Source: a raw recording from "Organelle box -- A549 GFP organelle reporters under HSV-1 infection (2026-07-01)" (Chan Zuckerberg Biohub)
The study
Live A549 human lung adenocarcinoma cells, each well carrying one GFP-tagged organelle marker, are left uninfected or given mCherry-tagged herpes simplex virus 1 (HSV-1) at MOI 3 and imaged on a spinning-disk confocal.

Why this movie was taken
It is one field of 16 from infected well B5, in a collection pairing organelle reporters with infection; 9 fields of well A5 are the uninfected control. It was not chosen for what it shows. Top left: GFP-tagged G3BP1, a stress granule marker (maximum projection, which may not span the cells' whole depth). Top right: label-free phase, one plane. Bottom left: the virus's mCherry, which fills infected cells, one plane. Bottom right: Hoechst (DNA), one plane. There are 7 frames, at 0, 3, 6, 9, 12, 15 and 18 h after virus was added; 0.351 µm per pixel. Cells can move, divide or detach unseen between frames. Fluorescence is shown with fixed contrast and gamma 0.7, and the brightest parts can saturate. Bleaching, drift and focus are not corrected. Fields of one well may overlap and are not independent replicates.

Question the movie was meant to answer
Do the G3BP1 signal, cell shape, viral mCherry and DNA stain change over 18 h after HSV-1 is added, and if so when and in which cells?

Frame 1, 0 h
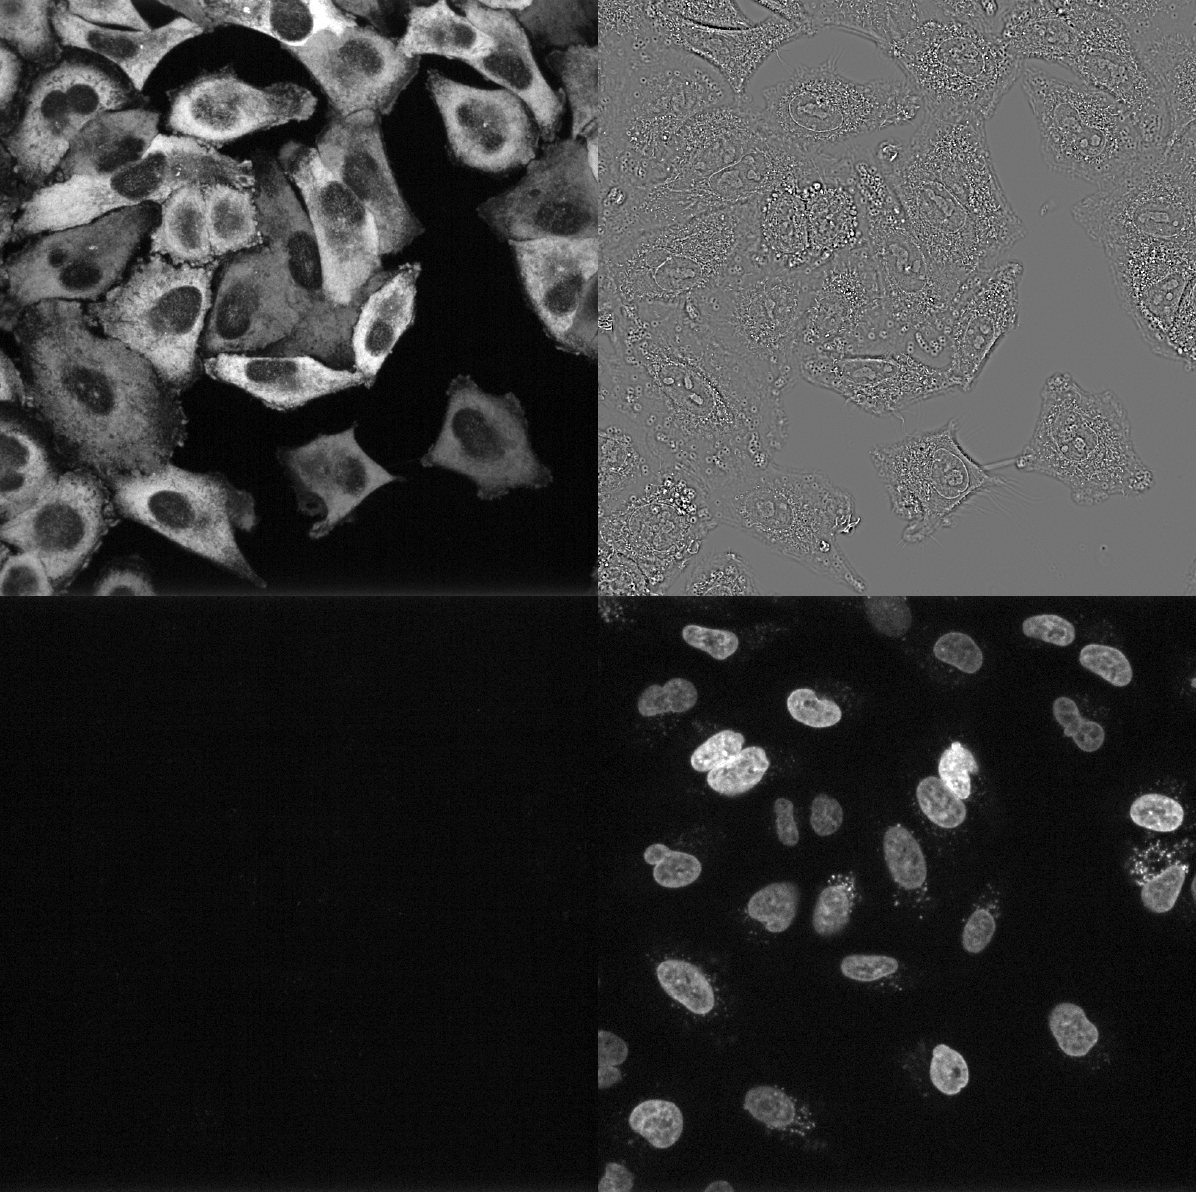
These A549 cells are at rest with respect to stress granules: G3BP1-GFP is spread through the cytoplasm and largely excluded from nuclei (nuclear signal about 0.28 of that in the surrounding cytoplasm), with no clear field of granules in any cell. G3BP1 is an RNA-binding protein. In other work, when translation initiation stalls, for instance after eIF2α phosphorylation by PKR, it binds the exposed mRNA and condenses with it into granules. HSV-1 makes double-stranded RNA that can trigger PKR, but it also encodes antagonists such as ICP34.5, Us11 and vhs, and granules were not seen with two wild-type strains [PMC4810271], so they need not form; the experiment tests whether they do. Reporter level varies several-fold between neighbours, probably reflecting expression and cell thickness, so each cell is best compared with itself.

Viral mCherry is at background, as expected before viral genes are expressed; it cannot show which cells have taken up virus. The cells are flat and spread in a loose epithelial sheet with open gaps, and prominent nucleoli and thin attachment fibres show in phase. Hoechst shows textured chromatin in oval nuclei, several of them lobed even before infection could act. Two cells form a compact, thicker pair with small dim nuclei; they could be recent daughters, but nothing here shows a division. Hoechst-positive specks beside some nuclei are also present already, possibly dye in lysosomes, so neither lobing nor specks can later be credited to the virus alone.

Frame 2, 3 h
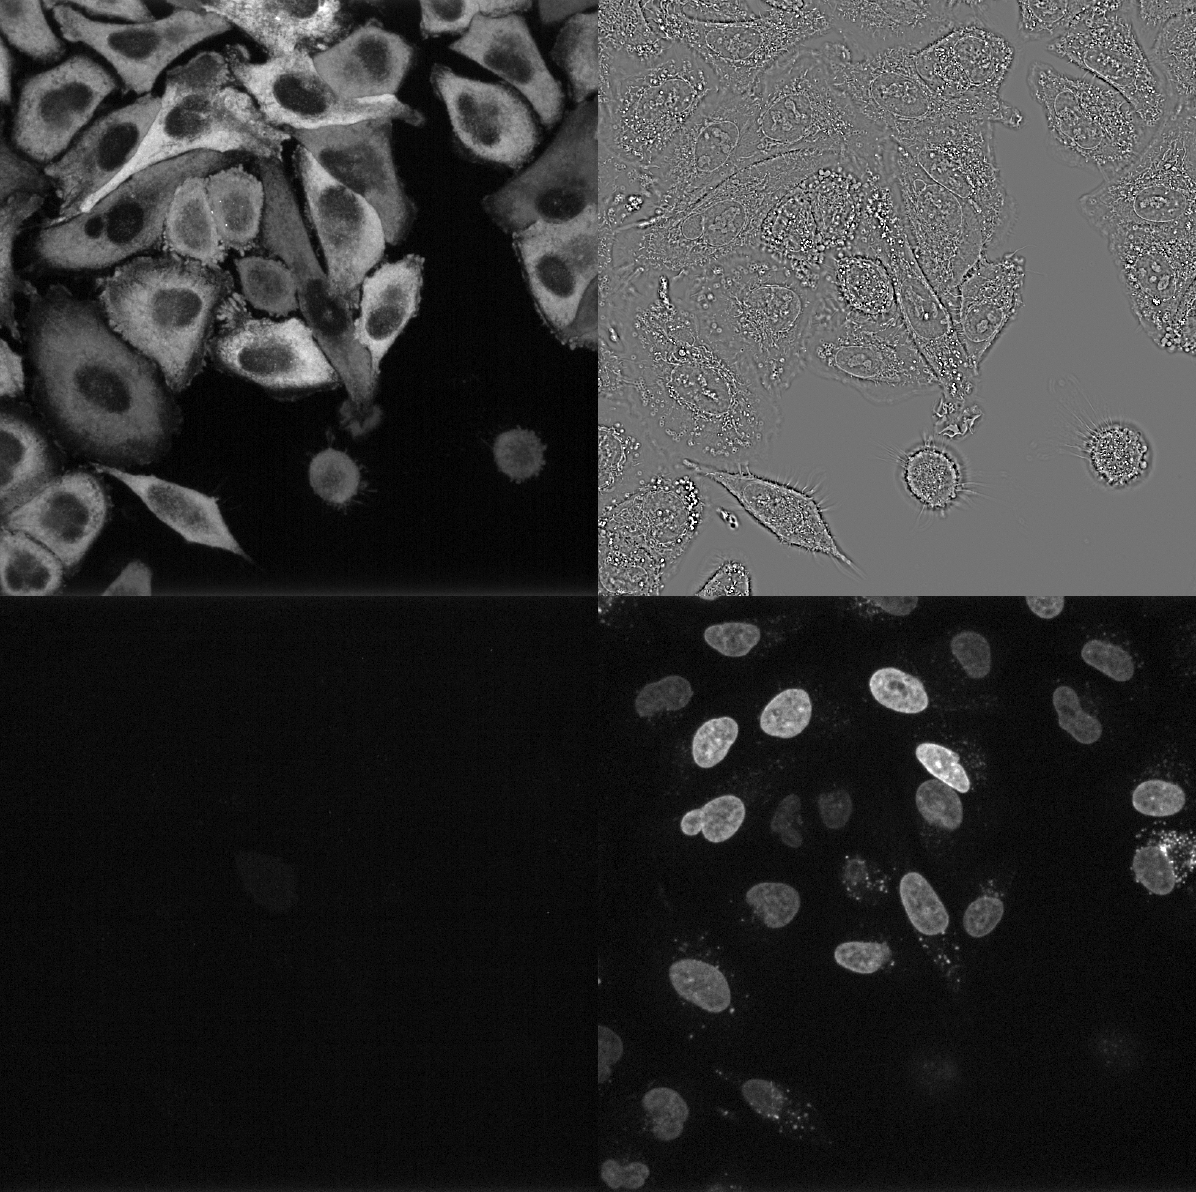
Infection is probably taking hold in this field, but without a clear stress-granule response. One cell in the middle of the sheet, with Hoechst-positive specks beside its nucleus, now carries faint viral mCherry, so viral gene expression has begun there. It was spread at 0 h and has contracted into a small compact body, with G3BP1 still diffuse but less clearly excluded from its nucleus. Across the field G3BP1 still spares nuclei as at 0 h.

The two isolated cells have rounded up, leaving radial retraction fibres, and a cell by the gap has narrowed to a spindle. All three lack detectable mCherry, so early infection, ordinary adhesion loss and, for the rounded pair, mitosis all remain possible; the rounded nuclei are too out of focus to judge. Another cell has elongated into the gap with a ruffled tip, so motility continues. The sheet as a whole has given up a little ground, from about two thirds of the field to just under 60%.

A few G3BP1 puncta lie at the contact between the two compact paired cells, too few to call granules.

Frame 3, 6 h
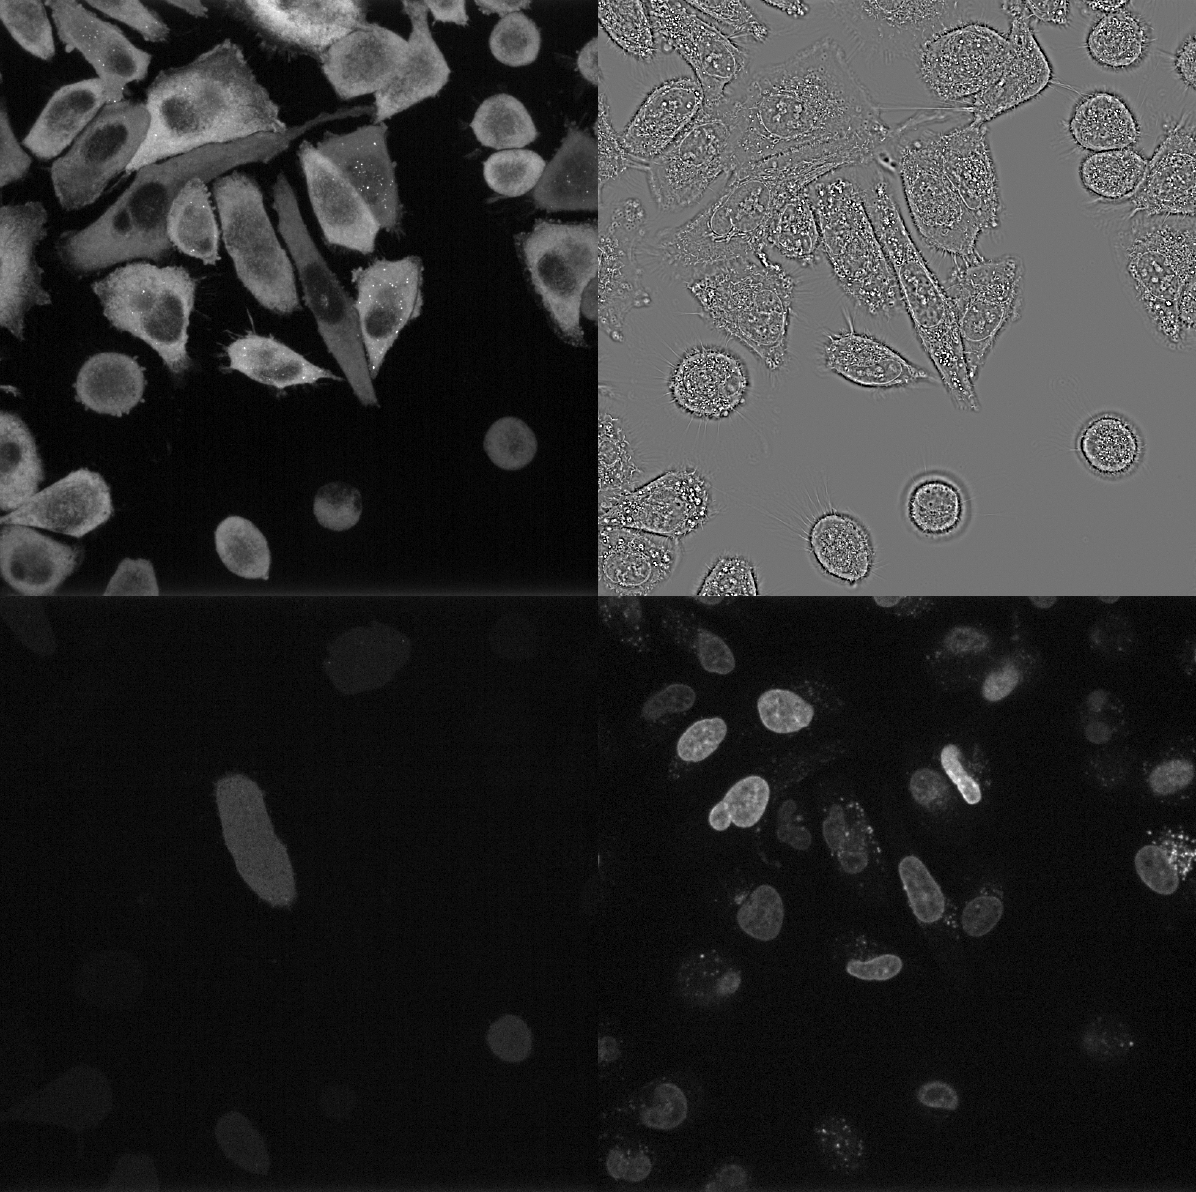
Infection is now changing the whole sheet, although viral mCherry is clear in only a few cells. The cells draw in until they cover about 45% of the field, and G3BP1 is less well kept out of nuclei: the typical nuclear-to-cytoplasmic ratio doubles from about 0.28 to 0.57. Cells that are still spread and mCherry-negative mostly keep low ratios, so thickening of contracted cells in projection probably explains part of this; real entry or a leakier nucleus could add to it. The brightest mCherry cell has one of the weakest exclusions.

Small bright G3BP1 puncta have appeared in several cells around the gap, all at or very near background mCherry, while the cells with the strongest mCherry keep G3BP1 diffuse. One reading is that translation stalls in bystander or very early infected cells, while viral antagonists block granules once expression is strong. mCherry lag makes the two hard to separate, and puncta alone do not prove stress granules.

The brightest cell has probably arisen by fusion. It occupies the place of the 3 h mCherry cell and one of the compact pair, holds two nuclear profiles and the Hoechst specks, and contains about as much G3BP1 as those two cells together. Respreading with the neighbour lost fits that total less well.

One isolated cell rounded at 3 h now carries mCherry and has not divided, favouring infection over mitosis there; a large flat cell and cells across the gap have newly rounded with little or no mCherry.

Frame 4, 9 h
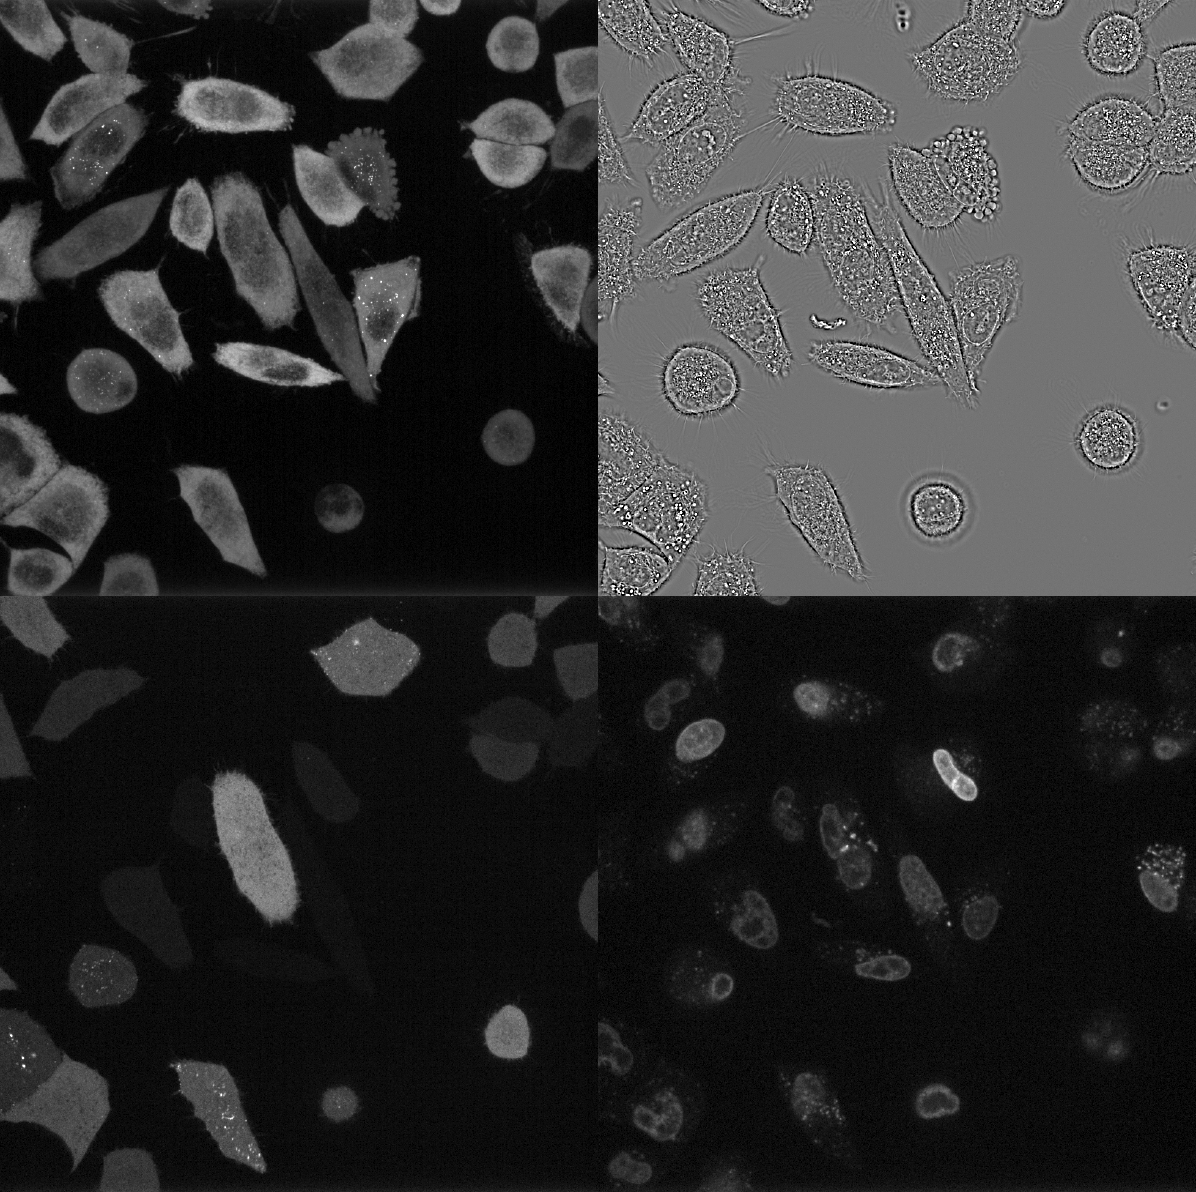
Viral expression now reaches about half of the cell area, and most G3BP1 puncta sit in cells that still lack it. Viral mCherry rises in the cells that had it and appears faintly in many more. Three cells around the gap that held puncta at 6 h have fewer or dimmer ones as faint mCherry appears, though one keeps a few. The mCherry-negative cells go the other way: the triangular neighbour and the dim blebbed cell gain puncta, and a third cell, nearly free of them at 6 h, has newly formed a bright cluster. That favours condensation before detectable expression followed by viral suppression, though granules could also clear unaided. The large cell that rounded by 6 h is an exception: it carries mCherry and newly forms G3BP1 puncta, so suppression is not uniform.

Several nuclei now show a Hoechst rim around a darker interior, consistent with chromatin pushed outward by viral replication compartments, as described in other cells [PMC6832731], although focus also varies.

Contraction continues, with cells now covering under 40% of the field: a bright spread cell and its long-tailed neighbour have drawn in, and the dim punctate cell has a blebbed edge. One rounded cell has respread while gaining mCherry, so rounding is reversible; its bright mCherry specks, unmatched in G3BP1, may be lysosomal.

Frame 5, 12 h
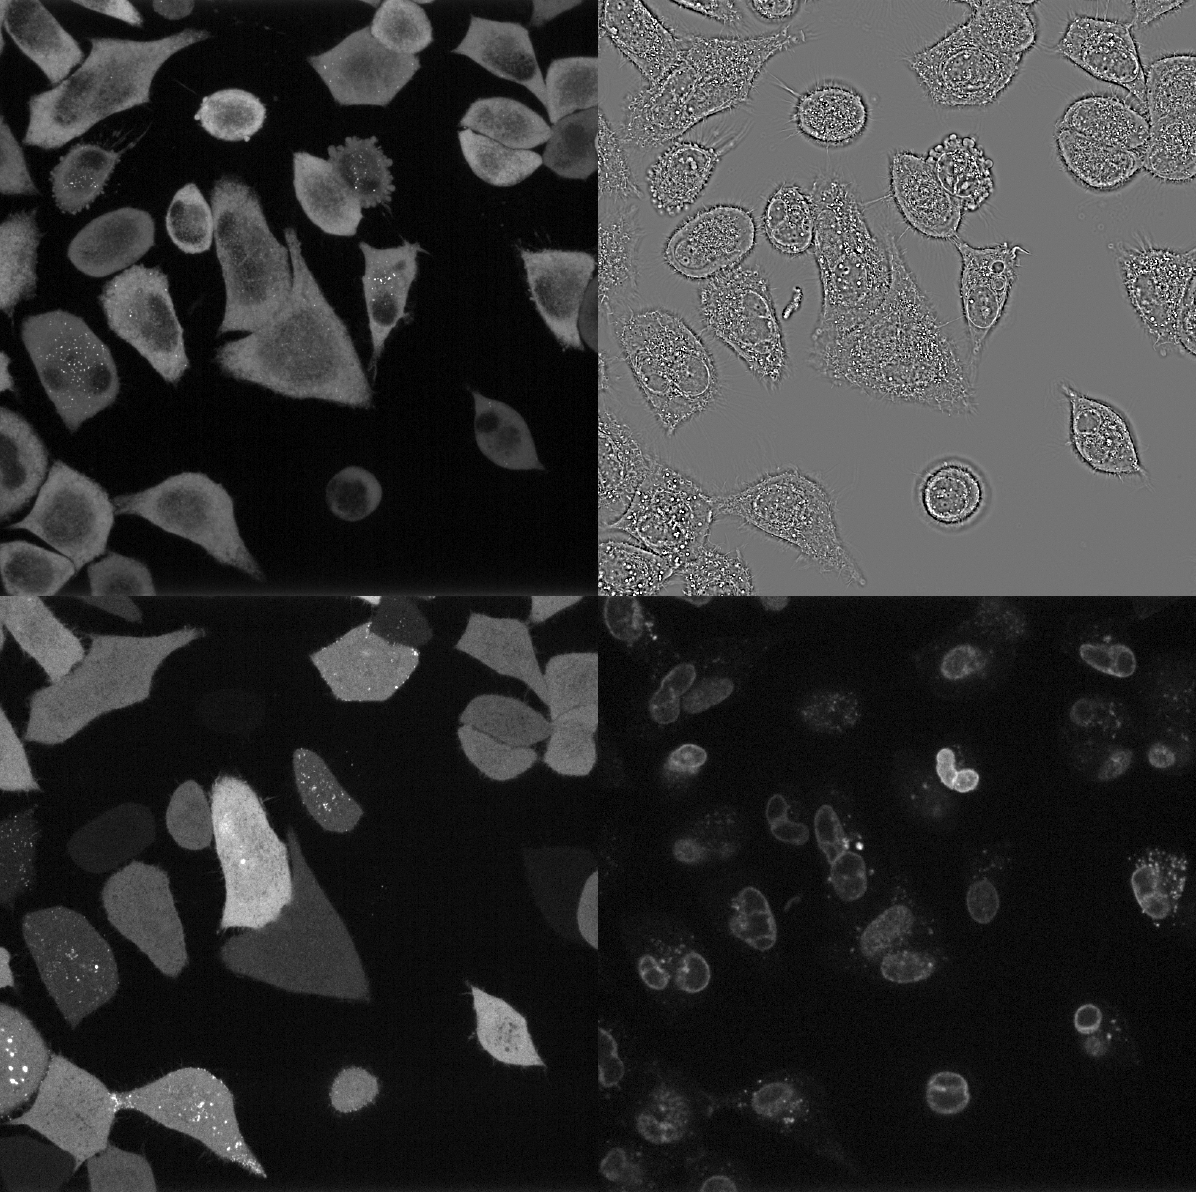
Infection now dominates the field, and a further pair of infected cells has probably fused. The long spindle and its neighbour beneath the brightest cell have been replaced by one broad body with two nuclei, even mCherry and even G3BP1, although the pair differed in G3BP1 before. It holds at least as much G3BP1 as both cells did, so mixing of cytoplasm explains it best; respreading after loss of one cell fits less well. A sharp mCherry step still separates it from the brightest cell, so the two remain unfused.

Late expression and adhesion are changing independently: three rounded cells have respread while mCherry rose, whereas several mCherry-poor cells have contracted. More nuclei show Hoechst rims around cleared interiors, now nearly half of those resolved, and one rim is crossed by a bar, strengthening the case for chromatin displaced by replication compartments.

The triangular, blebbed and shrinking punctate cells still have G3BP1 puncta, but roughly half as many as at 9 h, while their diffuse mCherry is at or barely above background. Their clearance therefore begins before the viral reporter is plain. The large respread exception does the opposite: its G3BP1 puncta multiply about fourfold although it carries mCherry. Its mCherry specks coincide with these puncta no more often than chance, so the two are probably different bodies. It showed one nucleus at 0–3 h and now shows two nuclear profiles; lobing or unseen division or fusion could explain that.

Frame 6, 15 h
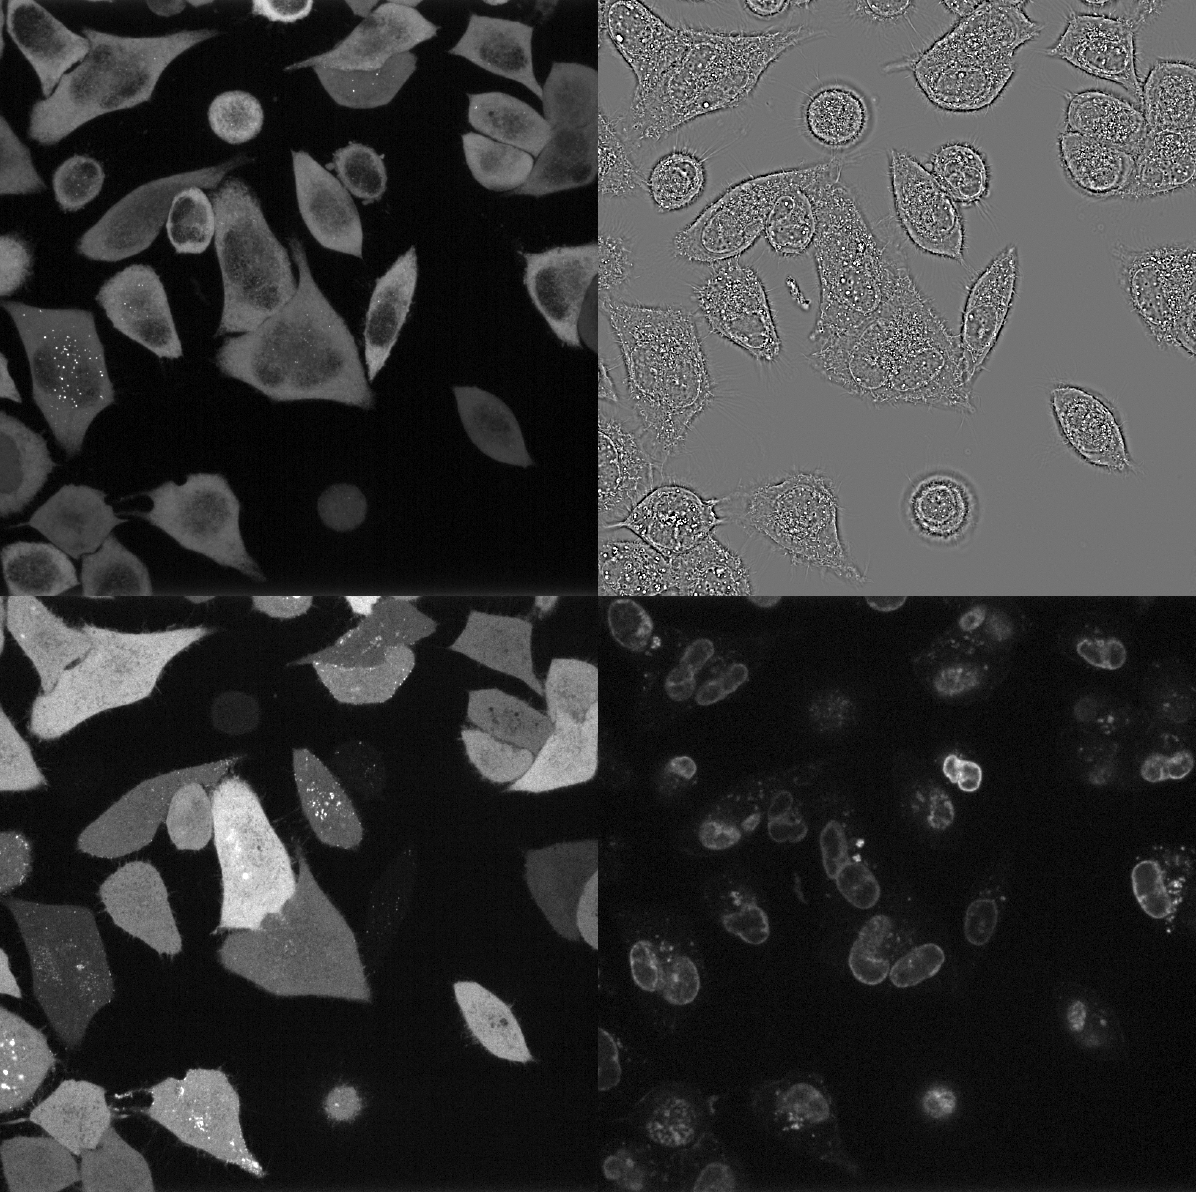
Viral expression keeps rising in most cells, and the mCherry-poor holdouts are clearing their G3BP1 puncta. The triangular cell, now a spindle, and the blebbed cell, now smaller and smoother, have lost most bright puncta just as faint mCherry appears, repeating the 6–9 h sequence. The third holdout, still shrinking, has also lost most of its bright ones, with mCherry only just above background. Proteins made before mCherry is detectable, or vhs delivered in the virion [PMC4810271], could suppress granules this early, but so could unaided clearance.

The large respread cell runs against this. Its G3BP1 puncta grow brighter while its mCherry stays level from 12 to 15 h, when its infected neighbour's rises by about 70%. Stalled translation holding back viral expression would fit, but weak infection would too. Its mCherry specks still do not coincide with the puncta.

The proposed 12 h syncytium gains mCherry evenly, consistent with one shared cytoplasm, and its step against the brightest cell persists. The dim oval cell has respread into a long, tailed form as its mCherry rose, while a lower cell has pulled back from its neighbour, leaving threads.

In the isolated spindle and round cell, G3BP1 no longer spares the nucleus, and Hoechst rims have become compact patches. Late nuclear damage or chromatin compaction would fit, but defocus could mimic the Hoechst change.

